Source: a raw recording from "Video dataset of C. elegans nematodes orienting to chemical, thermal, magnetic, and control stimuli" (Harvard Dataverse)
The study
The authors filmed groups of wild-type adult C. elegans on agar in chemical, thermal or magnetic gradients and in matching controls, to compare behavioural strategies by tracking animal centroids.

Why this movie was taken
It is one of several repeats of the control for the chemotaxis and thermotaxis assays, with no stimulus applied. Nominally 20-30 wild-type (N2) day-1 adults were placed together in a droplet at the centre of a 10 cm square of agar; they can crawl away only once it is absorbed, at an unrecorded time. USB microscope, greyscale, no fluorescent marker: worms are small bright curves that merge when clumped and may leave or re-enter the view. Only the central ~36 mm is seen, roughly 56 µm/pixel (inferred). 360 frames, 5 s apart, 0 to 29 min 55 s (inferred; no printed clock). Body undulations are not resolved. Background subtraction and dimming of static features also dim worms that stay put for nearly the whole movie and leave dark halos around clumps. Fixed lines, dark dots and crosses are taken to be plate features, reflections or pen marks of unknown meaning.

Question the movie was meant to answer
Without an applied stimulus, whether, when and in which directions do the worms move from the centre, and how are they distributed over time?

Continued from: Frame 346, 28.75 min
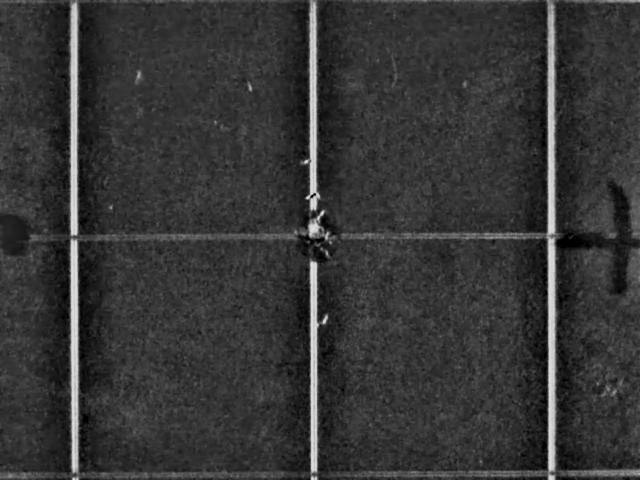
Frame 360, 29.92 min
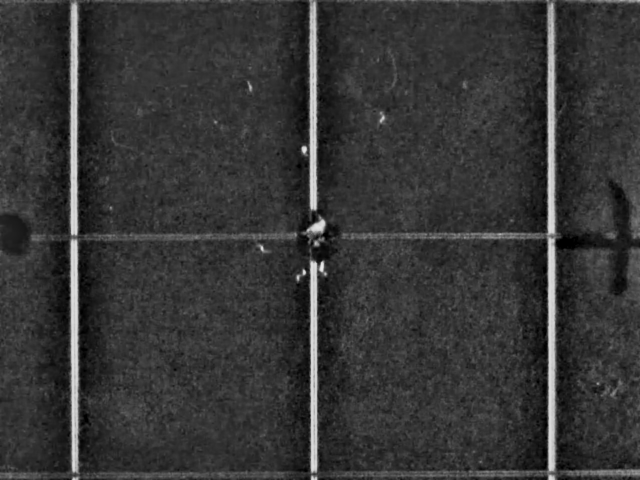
Leaving, turning back and fresh release all continue as the recording ends. The long-distance runner keeps crawling at about 0.2 mm per second, curving as it goes, and is about 15 mm from the centre at the edge of the view by 29.08 minutes before it disappears, so it has most likely crawled out. A worm on the opposite side reaches about 7 mm at 29.34, reverses its course and comes back to roughly 2.5 mm at about 0.14 mm per second. Keeping speed through the change argues for reorientation rather than fatigue. A third leaves the clump's margin at about 28.9, runs steadily at nearly the same speed to about 8 mm by 29.84, and is slightly closer in at 29.92, so it may have begun to turn or reverse. A fourth lingers 4-6 mm out.

By 29.92 fresh bodies lie about 2 and 3 mm out on two sides, one having moved about 1.5 mm in 10 seconds, so liquid no longer firmly holds animals at the edge.

Without an applied stimulus, then, crawling beyond the droplet began soon after 14 minutes, and excursions lengthened, consistent with widening local search. Frequent returns leave moisture or worm-derived cues at the centre possible. Short excursions went to every side, but most sightings beyond 8 mm fell within one quarter of the plate. They come from only a few animals, so chance, trails and an unintended cue all remain possible.

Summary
Each worm's body-wall muscle, driven by motor neurons, bends the body. Those bends give net travel only once the body grips agar, and sensory and command interneurons then set how often it reverses or turns. At 0.00 min the population is one compact mass. Until about 9.5 min it reshapes from teardrop to ring with no body clearing it, probably because surface tension holds swimming worms in the droplet. Bodies first slip past the edge at 9.6-11.3 min and stay within about 2 mm. Crawling near 0.1 mm per second begins soon after 14 min, with one worm out to 4.6 mm and back, and two more reach about 5 mm by 16.0-16.5, yet all are back by 17.9. From about 20 min several worms are out at once, and excursions lengthen to 8 mm (21.9), 10-11 mm (23.3), about 13-15 mm (24.0-24.4) and 16-18 mm (25.9-26.4), some at about 0.2 mm per second. Some worms probably leave the view, and at least one enters it. Regrouping near 26.4 gives way to new release by 28.3. At 29.92 a substantial clump remains, with separate worms about 2-8 mm out. Widening local search is my inference; no neural activity was recorded.

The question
The movie answers this partly. Worms do leave the centre without an applied stimulus: just past the edge from about 9.6 min, in crawls of several millimetres from about 14, and in numbers from about 20-22. Short excursions go to every side (16.50, 20.00, 29.92). Beyond 8 mm, however, about 85% of sightings fall in one quarter of the plate, including the parallel trio near 24.9, while exceptions go elsewhere (8 mm at 21.9, and the 15 mm run at 28.7-29.1). These come from about seven excursions with shared or lost identities, so this is a skew, not an established heading. Other controls differ: far worms favour one sector in one plate and are spread more evenly in another, and single N2 worms elsewhere run directionally without stimuli but without favouring a sector (PMC3818405). The distribution stays centre-weighted: all clumped at 0.00, about nine separable bodies by 24.09, two near 16 mm at 26.17, and a clump at 29.92 still covering roughly three-quarters of its starting area, though packing affects that. Release was late here: in other controls checked, worms were already outside by about 5 min and the central clump had largely broken up by 20-30 min. Merged bodies, lost identities and animals outside the view prevent a full count.

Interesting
1. Worms several millimetres out repeatedly turn and come back toward the centre, several of them rejoining (14.8-17.9, 21.9-22.7, 26.2 and 29.3-29.9 min). Moisture or worm-derived cues might attract them, or turning alone could suffice. Indole ascarosides attract N2 hermaphrodites (PMC3254649), although the related ascr#3 repels them (PMC3254651). I am confident of the returns, though not of every identity, and unsure of the cause. Test: compare returns with a random-walk model, then use single worms, worm-free conditioned droplets and *daf-22* mutants, which lack these pheromones.

2. Two worms converge on one bearing and run outward one behind the other at about 23 min, three run nearly parallel at about 24.9, and most later far sightings lie in the same quarter. This could mean trail following, a plate cue or chance; confidence is low. Test: rotate the plates, image at higher resolution, and release worms on agar with and without earlier tracks.

3. Excursions lengthen after about 21 min. This could reflect the decline in reorientations after food removal, which is abrupt in only about half of worms tracked singly elsewhere (PMC12310198), drying agar, or both; I am moderately confident of the trend but not the cause. Test: track reversals at higher frame rates in worms placed dry or in droplets at known times off food.

